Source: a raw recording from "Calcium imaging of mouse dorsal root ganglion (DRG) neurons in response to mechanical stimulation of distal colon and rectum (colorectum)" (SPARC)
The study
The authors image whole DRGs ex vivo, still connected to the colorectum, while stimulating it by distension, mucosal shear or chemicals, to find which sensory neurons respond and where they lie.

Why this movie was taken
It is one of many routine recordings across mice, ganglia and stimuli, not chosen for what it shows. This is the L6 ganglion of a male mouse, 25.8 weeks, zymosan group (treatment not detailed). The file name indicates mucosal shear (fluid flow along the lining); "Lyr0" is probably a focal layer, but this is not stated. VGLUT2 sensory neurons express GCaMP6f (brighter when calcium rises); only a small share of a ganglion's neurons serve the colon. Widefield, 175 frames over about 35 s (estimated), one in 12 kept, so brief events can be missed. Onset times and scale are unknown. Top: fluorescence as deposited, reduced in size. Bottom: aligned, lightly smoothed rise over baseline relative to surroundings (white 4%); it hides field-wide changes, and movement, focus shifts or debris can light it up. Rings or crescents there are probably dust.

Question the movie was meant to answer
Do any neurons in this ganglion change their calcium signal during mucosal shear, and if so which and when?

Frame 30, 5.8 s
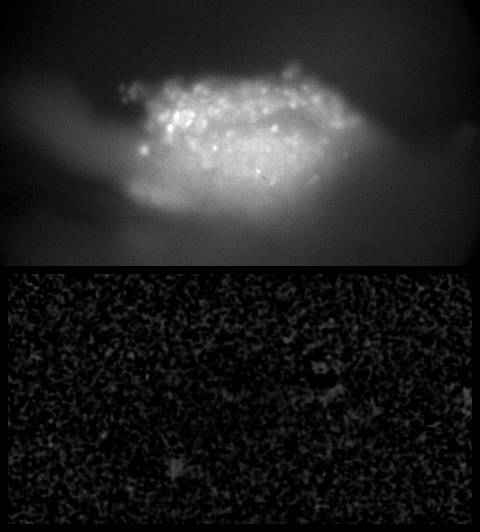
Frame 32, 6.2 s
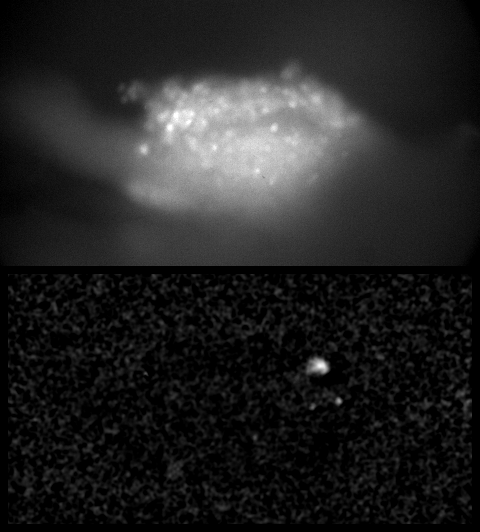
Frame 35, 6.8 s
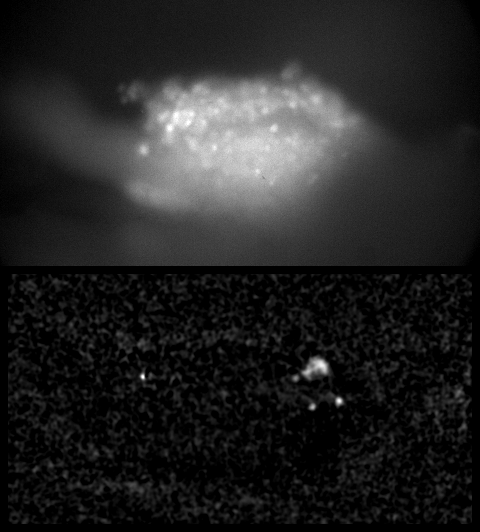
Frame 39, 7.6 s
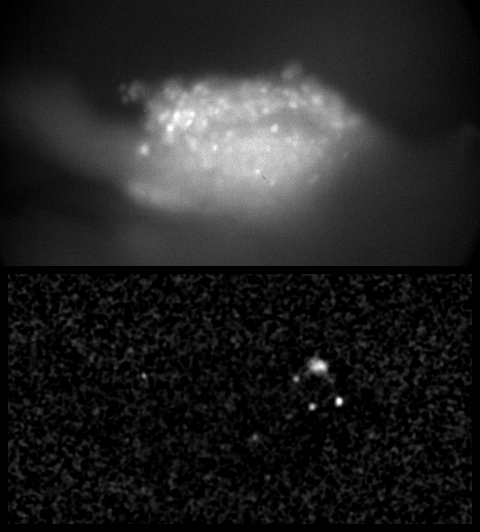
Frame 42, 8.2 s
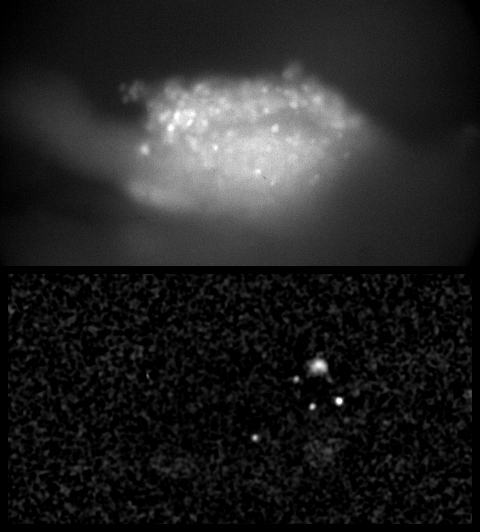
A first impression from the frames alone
A tight group of neurons starts within half a second and holds raised calcium for the whole rocking period. Seen: four sites, all in one small region, rise between about 5.6 and 6.4 s as the tissue starts to rock, stay up in both sharp and soft phases, and fall near 28 s. The many well-focused somata elsewhere do not follow them. Known: only a small share of L6 neurons serve the colon. Inference: these are slowly adapting colonic afferents whose somata lie together. The notes report the same sites rising in a second shear recording and a probable distension recording, so they may respond to more than one kind of force. The clustering could reflect somatotopy, coupling or cross-excitation between neighbouring somata, or chance and the choice of focal plane.

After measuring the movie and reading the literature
Neighbouring gut-sensing neurons stay active during flow
In one mouse ganglion, five spots close together at one end, probably nerve cells, brighten within about half a second of each other during what is probably flow through the colon; four also brighten in a second flow recording, most also respond to probable stretch, and the grouping is not shown to be more than chance.

The tests that would settle the cause, conduction block, gap-junction block and a pressure record, are not in the data, and the tests of clustering came out mostly against it. What is solid is the response. After re-aligning the raw fluorescence, all four named sites near the tapered end of this L6 ganglion rise by 4-8% and stay up through most or all of the rocking period, while none of 1,293 random patches exceeds 1.5%. Half-rise times span 5.79 to 6.14 s. A fifth sustained site and a sixth, flickering one lie among them. Displacement precedes the calcium by about 1.5 s and explains at most a fifth of the plateau fluctuations. The 'large soma' is probably out-of-focus tissue holding one or more cells.

All four repeat in a second shear recording from another focal layer. In recordings that are probably distension, three of the four (A, B, C) exceed random patches in 4 of 4 steps in one layer and 3 of 4 in the other; D does so in 3 and 1. A third shear layer was inconclusive because of defocus. The diversity of stretch responses, the uncorrelated residuals and the silent neighbours favour separate neurons over coupling, which slow sampling cannot fully exclude.

'Slowly adapting' fits two of the four, B and C. A sags by about 40-50%. D holds through shear but fades within most distension steps; that pulses of flow re-excite it is inference. For B and C a shear response matches a modest distension step, so flow may act by stretching the gut.

The four sites are closer than random visible somata (p=0.006), but pooling all 11 responders of both shear layers removes this (p=0.14). Responders that stay active are mostly at one end, 7 of 8 (p=0.0003), yet their separation is not significant (p=0.105), and the contrast with non-sustained responders is p=0.20 and p=0.033 in the two layers. Weak negative-going peaks also gather at that end in layer 1, and another mouse's L6 has 11-15 sustained sites scattered across it, though its stimulus window is unknown. All of this was chosen after seeing the data, in one ganglion.

The authors already define neurons answering both shear and distension as muscular-mucosal afferents (PMC7991386), and their earlier map finds these widespread in L6 (PMC6513768). Only the sustained-versus-brief distinction is left as possibly new. I conclude that this is a clear example of a known kind of afferent response, with an unproven hint of regional grouping.

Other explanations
1. Flow distends the gut, so stretch is the stimulus. For: B's shear plateau (7.7-8.6%) lies between its first and second distension steps in both layers; C's is near the second step. Against: D's shear response exceeds its response to the low steps. About 50% for A, B, C; no pressure record; overlaps with the best explanation.
2. Motion or focus artefact. Against for A-D: 0 of 1,293 random discs exceed 1.47%, motion R2 at most 0.20, same positions in two layers, calcium lags movement. For, at weaker sites: in layer 1 shear 7 of 11 negative-going peaks lie at the same end, and site (294,80) has negative peaks beside it. Below 3% for B, C, D; about 30% for (294,80).
3. Coupling or cross-excitation. Against: D and E differ from A, B, C under probable distension; residuals uncorrelated; 17 of 18 visible somata in the same box stay below 0.7%. One frame in 12 cannot exclude brief or weak coupling. About 5%.
4. Scattered light making several spots. Possible for A's halo, E and F; unlikely for B, C, D, which are compact, separate and differently graded. About 3% for B-D.
5. Grouping by chance, focal plane or post hoc choice. About 70% for the grouping alone, after the other mouse and the pooled tests; about 30% for real enrichment in this ganglion.

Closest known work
Nearest: PMC6513768 (opened), same laboratory, mouse L6, GCaMP6f, distension and shear. Same: the response kinds, including 18.4% muscular-mucosal in L6, and a map of 718 L6 somata. Differs: it finds muscular-mucosal, mucosal and low-threshold cells widespread, with only high-threshold muscular cells clustered caudally, which speaks against a general cluster of cells like A-C; the passages read do not separate sustained from brief shear responders. It cites La et al. 2011, 2016 for unclustered colorectal somata. Left as new: only the sustained-versus-brief distinction and its possible position, in one ganglion.
PMC7991386 (opened): same classes and preparation; no within-ganglion map in the text read.
PMC11024818 and PMC9330736 (not opened, search openings only): satellite glia and neuron-glia signalling in ganglia, relevant to rival 3 only.

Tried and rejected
First alignment script failed on an unsupported argument; replaced by windowed cross-correlation. A percentile responder list lit up many edge and out-of-tissue points; used only to help list sites by hand. Sustained detector also gives 6 and 11 negative-going peaks above 6 MAD in the two shear movies, 3 and 7 of them at the cluster end; so (129,87) at 7.8 MAD and E at 7.5 MAD are weak, and (294,80) may be partly motion. Residual-correlation and motion-regression tests gave no support for coupling or artefact. Layer 3 not used as a negative. My earlier statement that the same sites all rise in four steps was too wide: D, E and F do not in layer 1.
Projection, averaging or excerpting: the display panel did not create the sites, since they are in the raw top panel. Local-surround subtraction could hide field-wide change or exaggerate A's edge, but raw unsubtracted plateaus are also up (A 6.6, B 6.9, C 3.1, D 6.0%). Keeping one frame in 12 may alias the rocking, hide single spikes and blur onset order; it could not create plateaus of 100 frames. Widefield stacking of depths could merge cells at A and affects the apparent spacing. Searches for tracing-based clustering and for colitis-linked coupling found no closer match.

